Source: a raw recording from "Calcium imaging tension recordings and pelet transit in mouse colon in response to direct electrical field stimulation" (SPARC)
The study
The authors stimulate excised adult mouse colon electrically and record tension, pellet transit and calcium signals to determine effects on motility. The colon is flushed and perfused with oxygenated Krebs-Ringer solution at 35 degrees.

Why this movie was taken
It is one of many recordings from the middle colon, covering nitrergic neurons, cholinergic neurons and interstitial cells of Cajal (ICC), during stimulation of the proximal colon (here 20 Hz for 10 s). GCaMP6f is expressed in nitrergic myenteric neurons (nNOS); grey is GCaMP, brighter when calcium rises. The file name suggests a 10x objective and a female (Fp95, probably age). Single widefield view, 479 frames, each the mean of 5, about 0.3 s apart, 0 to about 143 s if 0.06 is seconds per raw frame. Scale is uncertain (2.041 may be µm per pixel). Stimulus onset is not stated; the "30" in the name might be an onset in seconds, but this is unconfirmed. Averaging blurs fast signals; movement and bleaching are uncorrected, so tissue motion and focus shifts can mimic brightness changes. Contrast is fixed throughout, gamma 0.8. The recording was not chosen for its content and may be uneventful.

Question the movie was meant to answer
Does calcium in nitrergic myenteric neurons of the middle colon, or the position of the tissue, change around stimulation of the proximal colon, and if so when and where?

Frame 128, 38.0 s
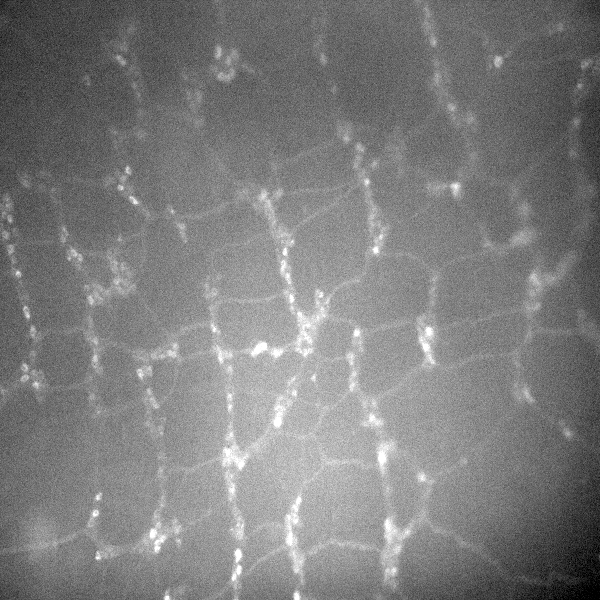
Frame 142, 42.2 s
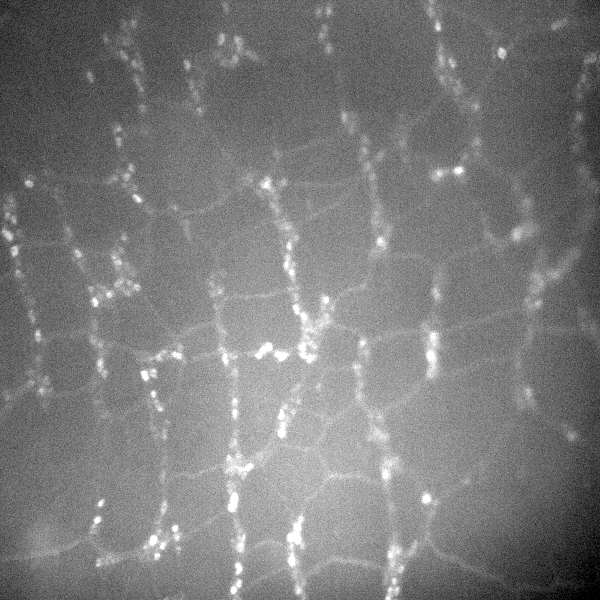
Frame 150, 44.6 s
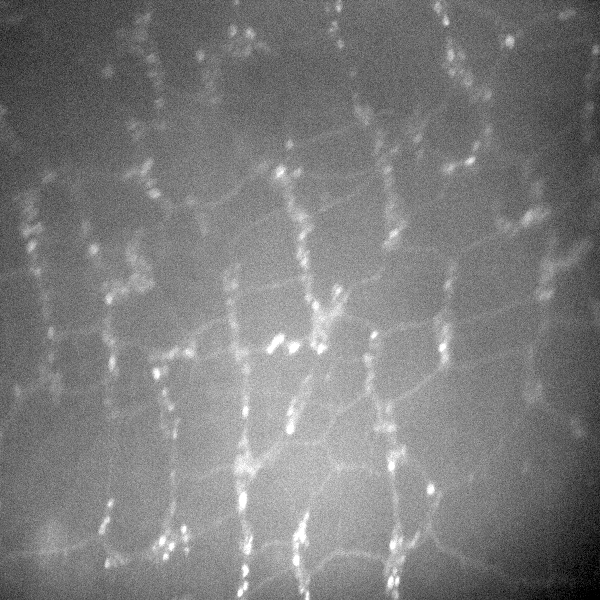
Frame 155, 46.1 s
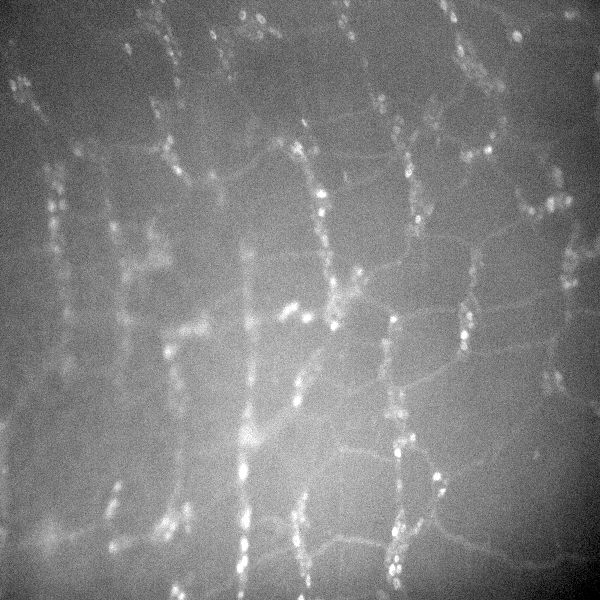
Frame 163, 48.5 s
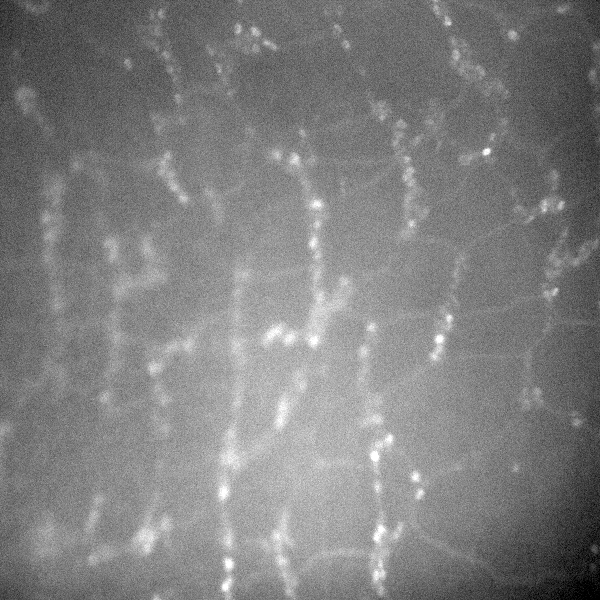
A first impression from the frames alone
A small subset of nitrergic neurons holds high calcium for most of the response while most neighbours decay. Seen: at 40.7 to 42.2 s many cells are bright, but by 44.9 to 46.1 s only a few still stand out strongly, including the cross-link pair, the oblique ganglion's tip cell and the cell below the branch point. That last cell is unremarkable at 38.0 s, clear by 40.7 s and still distinct at 48.8 s, so it also looks recruited late. Their brightness drops by 50.0 s, although defocus adds to that drop. Inference: nitrergic neurons may split into phasic and sustained responders, perhaps motor neurons and interneurons, or cells with different amounts of synaptic drive. Because the sustained cells fade when the presumed train ends, ongoing input is likelier than an intrinsic plateau.

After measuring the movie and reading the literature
Some inhibitory gut neurons stay bright longer
In one recording of stimulated mouse colon, five inhibitory neurons (or small clusters) picked by eye did stay brighter than their neighbours until about the end of the stimulus, but brightness across the field faded along a continuous range, so they are not shown to be a separate kind of cell.

The tests that would establish sustained responders as a class are missing or negative. The same cells were not seen in a second train, none can be identified, and in the one other movie with enough spots a mixture model prefers a single population. What remains is narrower.

Five of five named spots stay above their neighbours late in the response of this one movie, and patch strips show the same bodies persisting. The cell below the branch point holds a plateau from about frame 132 to 164 and is gone by 168; its automatic track slipped and was redone by hand. It was not recruited late: its half-rise matches the field median. Nor are these cells a rare subset. With a fixed peak window, four of them give 0.80-0.93, inside the middle half of 95 unsaturated spots (0.28-0.98).

Could the data handling have made this? Partly. All five spots clip at 255 for 13-31 frames, which inflates persistence. Averaging five raw frames hides whether a plateau is steady or repeated brief firing. Widefield blur mixes cells with fibres. Tissue moves and the left field defocuses, and a defocus episode without stimulation reproduces some of the spread. Against focus as the whole cause, 60 of 95 spots that did not lose sharpness show the same spread, though that index also depends on calcium contrast.

In a second nitrergic movie the tissue hardly shifts until frame 163. There 7 of 86 spots keep over 0.6 of peak and 35 of 86 under 0.1; neighbours differ as much as random pairs. The odd/even agreement (r = 0.96) comes from interleaved frames of one train and cannot exclude fixed background error; focus there was not separately measured. Both other nitrergic movies decayed as populations by frame 152, earlier than this one (165), so persistence to the train end is not general.

Mechanism is untested. If the paper's clock applies (20 frames/s, stimulus at 30-40 s), the fall at frames 164-168 follows the train end and would suit continuing input. Contraction blur begins at the same moment, so an intrinsic plateau remains possible.

The nearest paper opened, PMC11937701, probably the source, reports a near-universal nitrergic response to proximal stimulation and off, short on and long on cells during contraction. PMC4639702 reports sustained nitrergic trains in spontaneous complexes. What is left is graded persistence within the electrical train, seen in two fields: a modest new case of known heterogeneity.

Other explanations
1. Defocus, movement or fibre/background contamination produces much of the spread. For: left-field sharpness falls 5.3, 4.4, 3.2 at frames 142, 150, 164, and stimulus-free defocus gives a 0.55-1.24 spread; negative indices in other2. Against: same spread in 60 ROIs whose sharpness did not fall; still tissue in other2. About 20% as the main cause; certainly a contributor.

2. Clipping. For: all five named spots clip. Against: they exceed neighbours in late, mostly unclipped frames; in other2, 31 clipped spots have low persistence (median 0.18). About 5% as the main cause.

3. The persistent cells are the paper's large 'long on' nitrergic neurons joining the contraction. For: that class exists (about 15-24%) and drift starts at frame 144-150. Against: persistence varies in other2 before its large movement. Soma size not measured. About 20%, overlapping the main explanation.

4. Two discrete classes. Against: BIC in other2; other3 BIC (-9.0, -4.6, -9.4 for 1-3 components, 11 spots) is uninformative. About 10%, overlapping.

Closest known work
Nearest: PMC11937701 (opened, several sections). Same preparation, region, sensor and stimulus; divides nitrergic cells into off, short on and long on by behaviour in the contraction, and reports a near-universal stimulus-locked response. Left as new: only a graded persistence within the EFS train, in one main field plus one other field.

PMC4639702 (opened, passages): nNOS-GCaMP3 mouse colon; some nitrergic neurons reduce activity in spontaneous motor complexes (proposed inhibitory motor neurons), others give long sustained trains (proposed interneurons). Spontaneous, not EFS.

PMC5816811 (opened, passages): local 20 Hz trains in mouse ileum, Wnt1-GCaMP3 at 1 Hz; no persistence classes among nitrergic cells in the passages read.

PMC8365335 (not opened, abstract only): cholinergic myenteric neurons with GCaMP6f.

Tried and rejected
TESTS THE CLAIM NEEDS. Same cells over repeated trains: cannot be run (different fields). Cell class: cannot be run (no stain). Two classes: run, came out against. Late recruitment: run, came out against. Focus-matched spread: run, supports a real spread within the limits of the sharpness index. Unclipped peaks for the named spots: cannot be run on 8-bit clipped frames. Soma size, cellular traces in ChAT, and separate focus in other2: not run.

FAILED STEPS. Alignment failed on an unsupported argument and a later run gave no output; FFT alignment replaced them. First ROIs in other2/other3 mixed fibres with cells; an isotropy filter was added but some fibre points probably remain. The below-branch automatic track slipped and was redone by hand.

